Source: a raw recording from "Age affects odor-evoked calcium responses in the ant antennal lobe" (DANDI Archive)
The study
The authors use volumetric two-photon imaging in living clonal raider ants (Ooceraea biroi) to ask whether odour coding in the antennal lobe differs between young, nurse-like workers (about two weeks old) and older, forager-like workers (about two months old). Ants were given five general odorants or two alarm pheromones at 3% or 48%, or the paraffin oil solvent.

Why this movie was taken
It is one of many such recordings, here a 20-day-old worker given 48% ethanol, a general odorant, from 2.4 to 7.4 s. GCaMP6s in Orco-positive olfactory sensory axons reports calcium in the glomeruli. Right antennal lobe; up is lateral, right is anterior. Top row: mean of 4 planes 25-70 µm deep; bottom row: mean of 4 planes 85-130 µm deep. Left: fluorescence, contrast set separately per row. Right: change from the mean of the first 3 volumes (dark grey none, brighter a rise, darker a fall). 40 volumes, 1.21 s apart, 0 to 47.18 s; pixels 0.385 µm. Only 8 of 33 planes are used, so other glomeruli are missed. Planes were aligned in x and y only; depth shifts and bleaching are uncorrected and can alter brightness.

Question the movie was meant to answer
Does calcium in the glomeruli change when ethanol is given, and if so where, when and in which direction?

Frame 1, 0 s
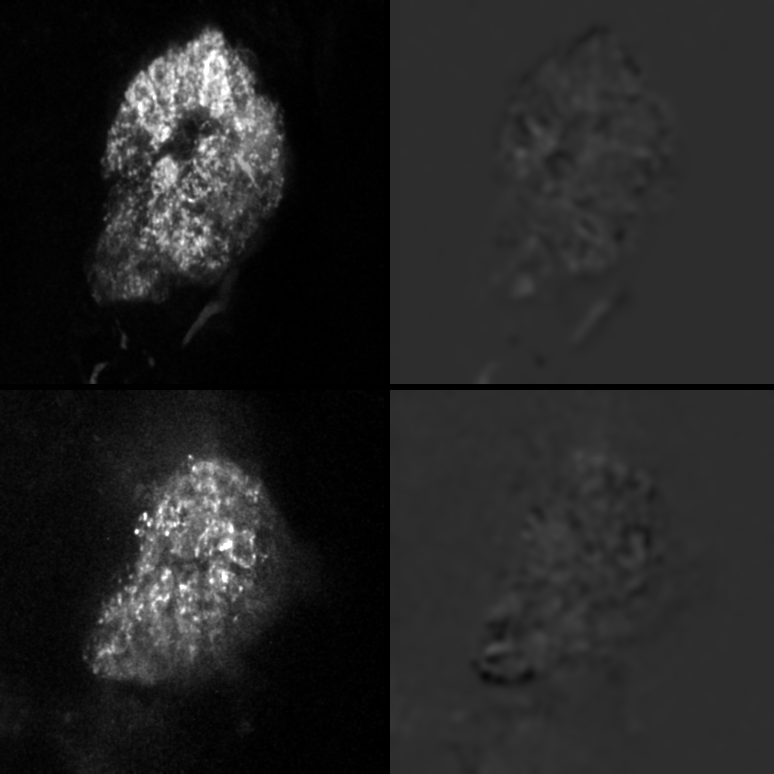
The antennal lobe is at rest here, before ethanol, and its sensory axons show only baseline calcium. These axons belong to Orco-positive olfactory neurons in the antenna. In ants, as in other insects, axons of neurons sharing a receptor generally converge on one glomerulus, where they synapse onto projection neurons and local interneurons. Odorant opens receptor-Orco channels, spikes reach the terminals, and calcium entry brightens GCaMP6s there. The signal therefore reports sensory input rather than projection-neuron output, although local inhibition could also shape it.

Resting GCaMP6s fluorescence shows the axon terminals packed into a dense, granular neuropil. In the shallower planes they surround a dark core, probably filled by tracts or processes without the sensor. The deeper terminals look more punctate. Uneven resting brightness can reflect axon density or sensor level, so it does not identify active glomeruli.

The change maps are nearly flat, with no glomerulus-sized rise that stands out. Paired light and dark edges at the deeper posteromedial margin suggest slight tissue movement. Ethanol starts at 2.4 s, and the experiment asks whether it recruits a few glomeruli, many, or none, and whether any are suppressed. GCaMP6s and 1.21 s sampling will blur fast timing.

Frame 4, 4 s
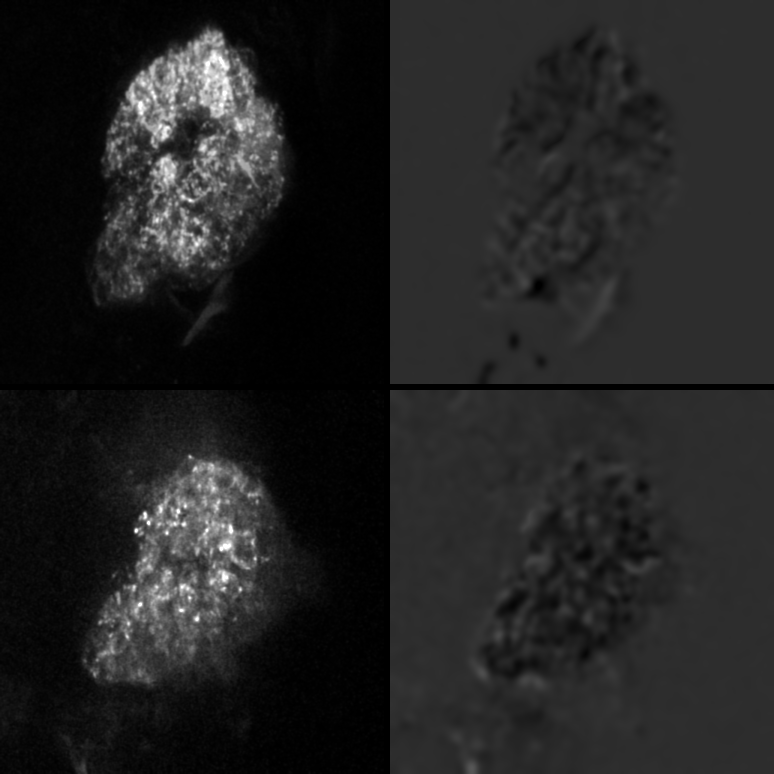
About 1.2 s into the ethanol pulse, the sensory axons show no convincing calcium rise: no compact, glomerulus-sized patch brightens at either depth. Instead, fluorescence falls in a mottled pattern across the lobe, most strongly in the deeper planes.

This drop probably comes mostly from the brain shifting in depth. Thin processes beyond the posteromedial lobe fade from the shallower planes while another appears in the deeper ones, and paired light and dark edges outline the lobe and its bright puncta. Calcium changes inside the axon terminals would not move structures outside the lobe in this way. The ant's own movement could displace the brain, but a link to ethanol is unproven.

Ethanol could also suppress spontaneous firing, or local interneurons could inhibit the terminals presynaptically, lowering their calcium. The drop does not follow glomerular outlines, so it is weak evidence for either. Odour delivery delay and the sensor's slow rise could still hide an early response, so this frame does not rule one out.

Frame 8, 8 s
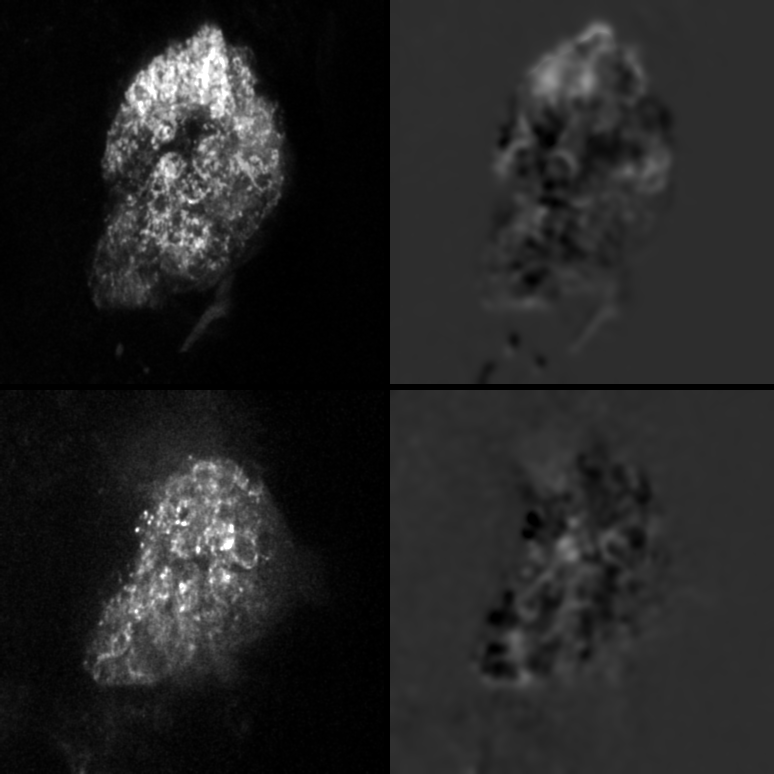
Calcium now appears to be rising in several groups of sensory axon terminals, the first likely response to ethanol. In the shallower planes, terminals near the lateral tip brighten by 6 s, more than 3 s after ethanol onset, and are about 28% above their starting fluorescence at 8 s. The anterior margin reaches about 20%, and so does a small patch on the posterior margin from 7 s. All remain just after the pulse ends. In the deeper planes, terminals near the centre of the lobe begin to rise at 6 to 7 s and reach about 24% at 8 s. Such regional recruitment fits axons whose receptors bind ethanol, though each patch may span several glomeruli.

Movement alone explains this poorly. At 7 s the shallow processes outside the lobe lie much as they did at 4 s, yet the lateral patch is bright only at the later time. A diffuse glow also appears at 7 s in the deeper planes, just lateral to the lobe and near the bright shallow patch, probably out-of-focus light from it. By contrast, thin rings near the core appear at 6 s, fade at 7 s and return at 8 s, so they probably reflect tissue shifting.

The falls around the core and in the other deeper terminals are patchy and flicker, so inhibition remains unproven. The lag could combine odour delivery and slow GCaMP6s kinetics.

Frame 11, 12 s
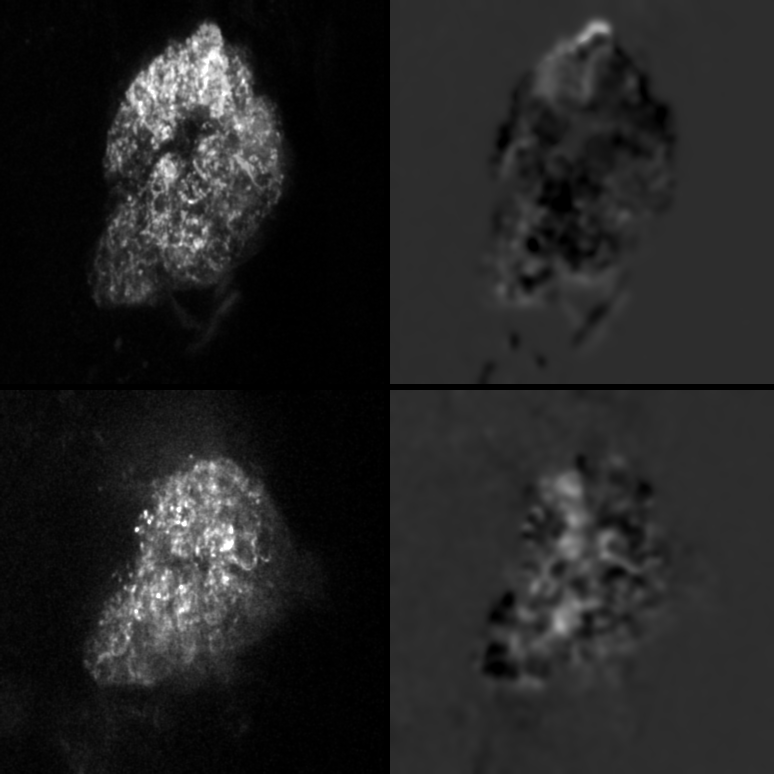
Calcium appears to be rising strongly in deeper axon terminals while the shallower ones decline. From 10 to 12 s a central patch stands about 40% above its starting fluorescence, and patches lateral and medial to it reach about 50%. Fluorescence across the whole deeper lobe also climbs above its starting level, against the fall expected from bleaching. These patches peak roughly 4 s after the pulse, so they could be a slow or prolonged response. In flies, calcium in receptor-neuron axons can outlast the odour or begin after it (PMC5960692), and in this same ant another odorant, 3-hexanone, raised deeper calcium for more than 20 s after its pulse.

Tissue shifting in depth still contributes and could explain part of the rise, especially the lateral patch, which jumps within one volume beneath the fading shallow patch. It does not readily explain patches that hold their places over successive volumes.

In the shallower planes, the lateral, anterior and posterior rises fall together: each is roughly 13 to 19% at 10 s, and by 12 s the anterior one is gone and the others are below 10%. This fits odour leaving the receptors and GCaMP6s decay. Movement is clear at 12 s, when the process beyond the medial lobe rearranges, the shallow core darkens abruptly and the lateral tip gains a bright rim. That drop is therefore poor evidence for inhibition.

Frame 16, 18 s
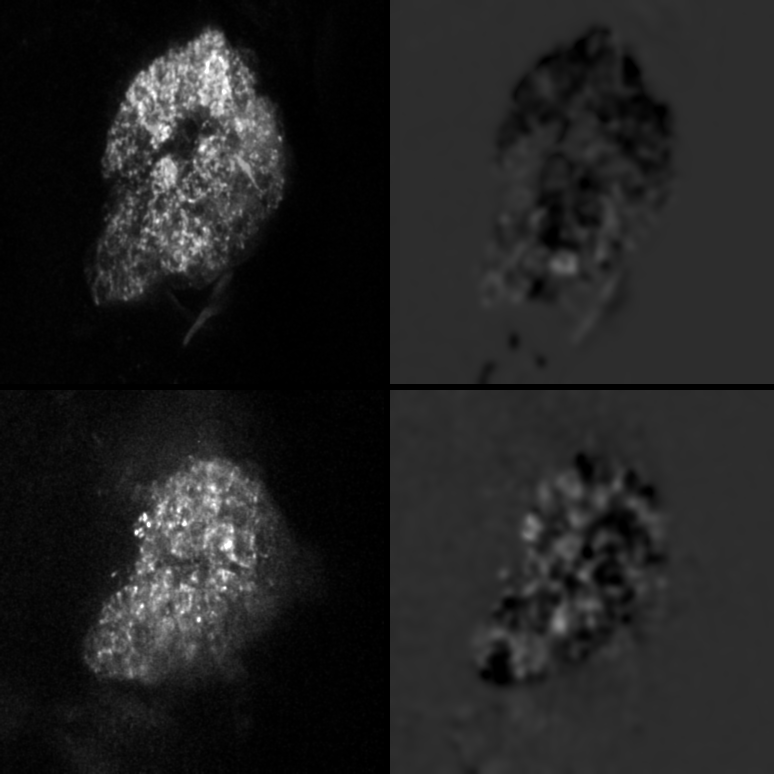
The deeper axon terminals probably still hold raised calcium, while the shallow response is over. Through 17 s the deeper central patch stays about 25% above its starting fluorescence and the lateral and medial patches 30 to 45%; at 18 s they drop to about 15 to 30%. Slow odour clearance or prolonged firing could sustain such a plateau. The drop at 18 s coincides with bright puncta rearranging at the posterior margin, so part of it is tissue displacement rather than calcium clearing, and displacement may also have added to the earlier brightness.

The shallow lateral patch is back at its starting fluorescence by 13 s, leaving only a thin rim at the tip, and the anterior rise is gone. This fits a transient receptor-driven calcium rise that ended after the pulse, within the slow decay of GCaMP6s.

The shallow lobe then falls below its starting fluorescence, most deeply at 16 to 17 s, and partly recovers by 18 s. Post-odour suppression of firing could lower calcium, but the fall spans much of the lobe and lacks glomerular outlines. Bleaching with superimposed depth shift is more likely. A small medial patch is bright at 13 to 15 s, fades by 17 s and returns at 18 s, so it is not a secure response.

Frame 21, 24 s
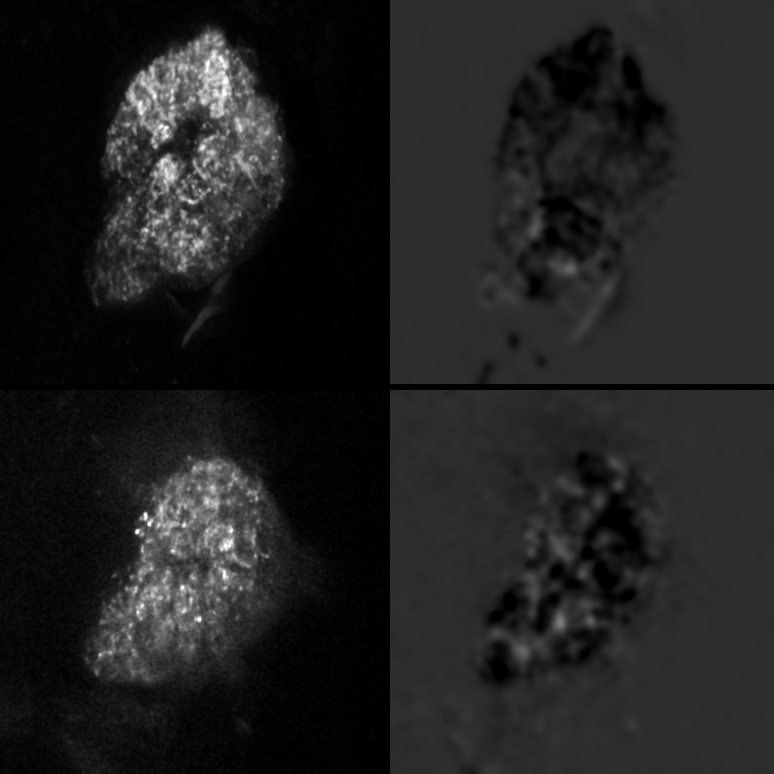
The deeper axon terminals gradually lose their raised calcium, and no new response begins. The central patch returns to about its starting fluorescence by 23 to 24 s, the lateral patch falls from about 24% to 7% above it, and the medial patch remains about 16% above it at 24 s. A fading, prolonged calcium rise would behave this way, although depth changes still add noise from one volume to the next.

The lateral and anterior terminals in the shallower planes stay below their starting fluorescence. Their fall deepens at 21 s, eases by 22 to 23 s and deepens again at 24 s, especially laterally. Such broad swings, long after ethanol ended, more likely reflect brain movement than waves of inhibition. At 21 s, thin streaks also cross the deeper posteromedial margin and are gone a volume later, as tissue slipping through these depths would produce.

Under these swings lies a steadier decline, clearest in the deeper anterior terminals, which sit about 20% below their start. The lobe as a whole declines by a similar amount in other ants and with another odour at low concentration, so bleaching is the simplest explanation and ethanol-driven suppression is not needed to account for it.

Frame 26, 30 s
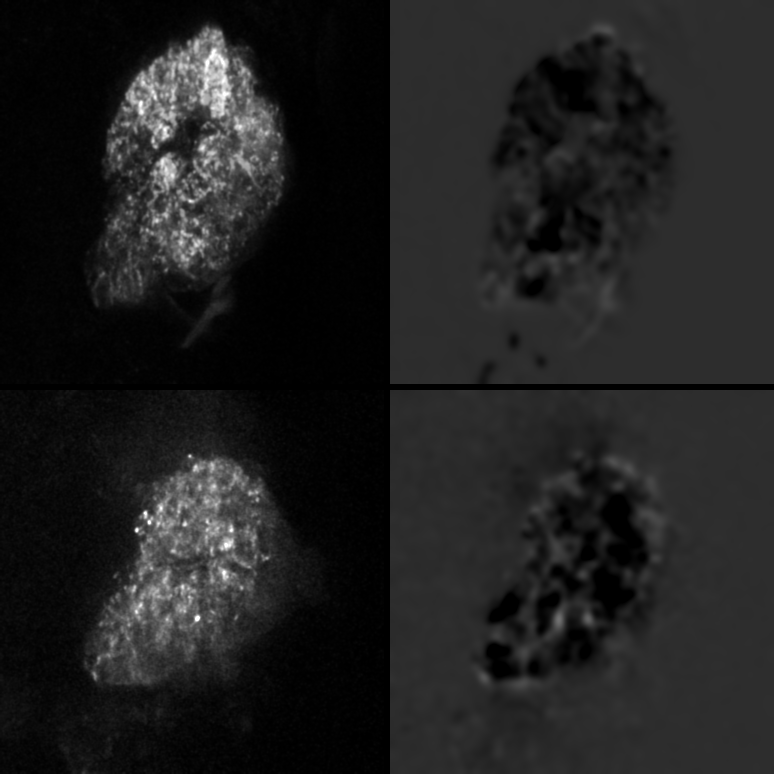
The sensory axons show no renewed ethanol response: no glomerulus-sized patch of terminals newly lights up at either depth. In the deeper planes the prolonged rise is nearly over. The central and lateral patches are within about 8% of their starting fluorescence, and the small medial patch, which still stands out, is only about 5 to 10% above it. Its persistence fits slow calcium clearance or terminals that bleach less than their neighbours, and a shift in depth could add to it.

The shallow terminals stay below their starting fluorescence. The fall deepens to 28 s, especially laterally, then eases abruptly at 29 s. At that moment thin processes beyond the posteromedial lobe come back into view at both depths, so brain movement probably drives this swing rather than changing inhibition. By 30 s those processes are gone although the easing remains, so they track it only loosely.

The deeper anterior terminals stay about 25% low throughout. By 30 s a thin bright rim borders parts of the deeper lobe and a dark cleft across its middle is sharper, which suggests a different slice of tissue is being sampled. Bleaching probably underlies most of the steady fall, but this movie alone cannot exclude lower resting calcium.

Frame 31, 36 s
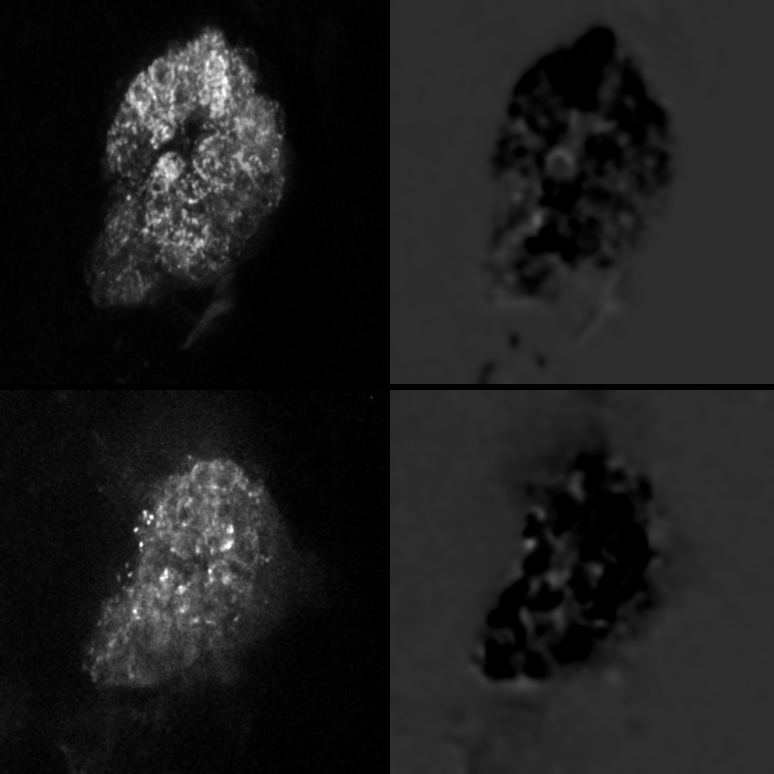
The sensory axons show no new ethanol response. Instead, terminals at both depths sink further below their starting fluorescence, and by 36 s the fall is the most extensive since 30 s. In the shallower planes it deepens at the lateral tip by 33 s, where the thin rim bright at 30 s is lost, and then spreads. In the deeper planes, anterior dark patches merge and the fall reaches most of the lobe.

Tissue displacement is still clearly involved. Thin processes appear beyond the posteromedial lobe at 34 s and are gone a volume later. By 36 s the deeper cleft has blurred, bright puncta have regrouped, and a ring outlines a rounded, probably glomerular, structure beside the shallow core, as expected if its cross-section has changed.

The slow dimming at both depths is about what other ants and another odour show by this time, so bleaching probably sets its pace, with depth shifts producing the sudden steps. A lobe-wide drop in resting calcium remains possible. The deeper medial patch declines gradually from about 10% above its starting fluorescence at 31 s to slightly below it at 36 s, so the last of the late rise has gone.

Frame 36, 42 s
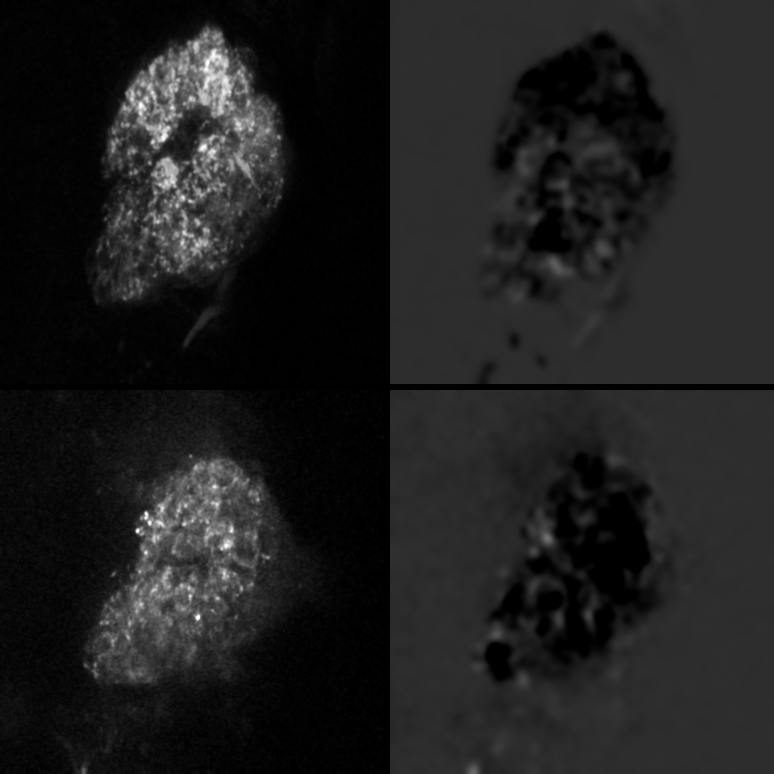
The sensory axons show no new ethanol response over this interval, about 30 to 35 s after the pulse. The shallow terminals' fall eases at 38 s, deepens again by 39 to 41 s, then eases around and medial to the core at 42 s, while the lateral terminals stay low.

Bleaching cannot produce such reversals, and local structure points to movement instead. The ring around the rounded, probably glomerular, structure vanishes at 38 s, is clear at 40 s and is lost again by 42 s. The process beyond the medial lobe blurs and dims at 40 s, then returns a volume later. By 42 s the shallow core has widened, a thin streak stands out among the anterior terminals, the deeper cleft has sharpened and a bright process appears beyond the deeper posteromedial lobe. The brain is probably shifting back and forth in depth.

The deeper fall becomes patchier, but anterior terminals remain low throughout. Bleaching, a lasting depth offset or lower resting calcium could underlie that steadier part.

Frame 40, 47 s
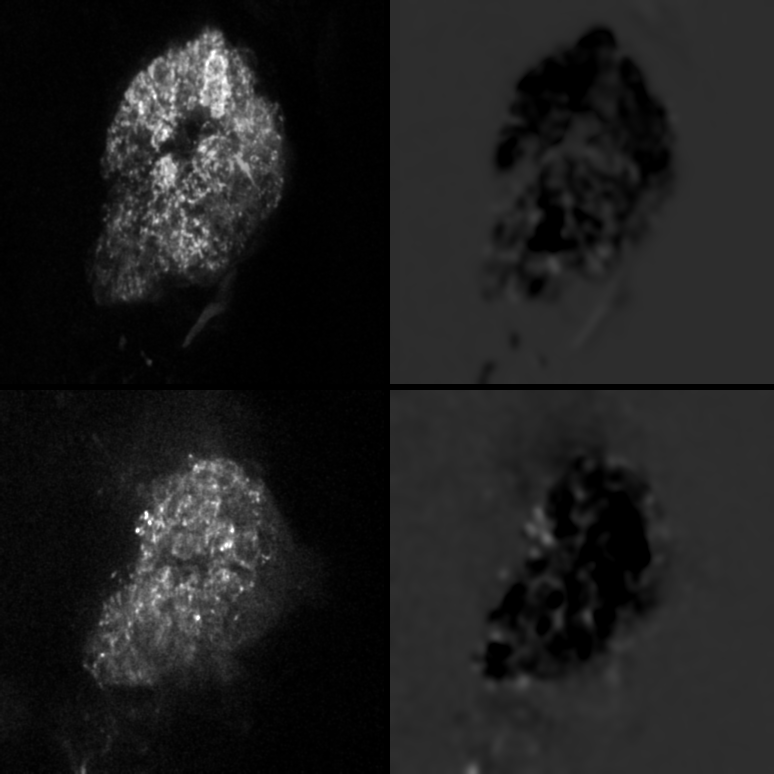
The recording ends with the sensory axons showing no new ethanol response, almost 40 s after the pulse. The falls at both depths are broadest from 44 to 46 s, then ease at 47 s, around the core in the shallower planes and in patches in the deeper ones.

The same back-and-forth movement probably drives this. The ring beside the core returns at 44 to 45 s and is lost by 46 s, and the process beyond the medial lobe dims at 44 s and recovers a volume later. The bright process beyond the deeper posteromedial lobe disappears after 42 s and is back at 47 s, when the deeper planes again closely resemble 42 s. The steady loss beneath these swings, about 20% at both depths, is similar in other recordings of the series, so bleaching explains it without inhibition.

Ethanol's most likely effect is a transient calcium rise in shallow lateral, anterior and posterior terminals, visible from 6 to 7 s and over by about 13 s. A larger, slower rise in deeper terminals grew after 8 s, peaked at 11 to 12 s and faded over the next 10 to 20 s; it is probably calcium too, but its link to ethanol is weaker. One trial without a solvent comparison cannot confirm that ethanol caused either rise.

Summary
Orco-positive olfactory axons carry odour input from the antenna to glomeruli. GCaMP6s reports calcium in their terminals, so a rise suggests increased sensory input, while spread across glomeruli shows how many receptor channels an odour engages.

The terminals were at baseline at 0 s. Early in the ethanol pulse, at 4 s, no convincing rise appeared, and a mottled fall accompanied a probable depth shift. From about 6 s shallow lateral terminals brightened, reaching about 28% at 8 s, with anterior and posterior rises of about 20%. All were over by about 13 s, consistent with odour leaving the receptors and slow GCaMP6s decay. Deeper terminals rose more slowly and further: central, lateral and medial patches reached 40 to 50% at 11 to 12 s, held high to 17 s and returned close to baseline between about 24 and 35 s.

Fluorescence otherwise fell by about 20% at both depths, most extensively near 36 s and 46 s. Similar declines in other ants and with 3% propionic acid point to bleaching. Structures inside and outside the lobe repeatedly appeared and vanished, so brain movement probably drove the faster swings.

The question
Probably yes, upward. Shallow lateral terminals, and more weakly anterior and posterior ones, rose from about 3 to 5 s after ethanol onset, were clear at 8 s and ended by about 13 s. Two other ants also brightened laterally at this time after 48% ethanol, while the propionic acid recording did not, which supports an ethanol response. The deeper rise, best seen at 12 s, is the largest in the movie. It is probably calcium: it developed over several volumes, its patches held their places, and similar structural drift in this ant's other ethanol recording produced no such rise. Because that recording and the two other ants lacked it, its link to ethanol is uncertain, and depth shift may contribute. Later falls, as at 24, 36 and 47 s, do not establish inhibition. Individual glomeruli cannot be assigned, and no solvent trial was compared.

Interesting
1. The deeper terminals peak about 4 s after the pulse, just as the shallow ones recover. Fly receptor-neuron axons can show prolonged or post-odour calcium (PMC5960692), and in this ant 3-hexanone drove deep calcium that far outlasted its pulse. Slow odour clearance, prolonged firing, spontaneous activity or partial displacement could explain it. Confidence: moderate for calcium, low for ethanol as cause. Test with repeated ethanol and solvent trials, an odour-concentration sensor and a co-expressed calcium-insensitive fluorophore.

2. Rings outline rounded structures beside the shallow core and in the deeper anterior lobe at 8 s. Sensory terminals may concentrate in glomerular rims, as in most honeybee glomeruli (PMC3807565), leaving centres to other processes. Confidence: low to moderate, because out-of-plane movement can also create rings in the change maps. Test with high-resolution stacks, synaptic labelling and electron microscopy.

3. The brain repeatedly shifts and returns to similar positions, as at 42 and 47 s. Feeding muscles, gut or haemolymph pumping could drive this, perhaps influenced by odour. Confidence: high for movement, low for cause. Test by filming mouthparts and antennae during faster imaging, with solvent trials.

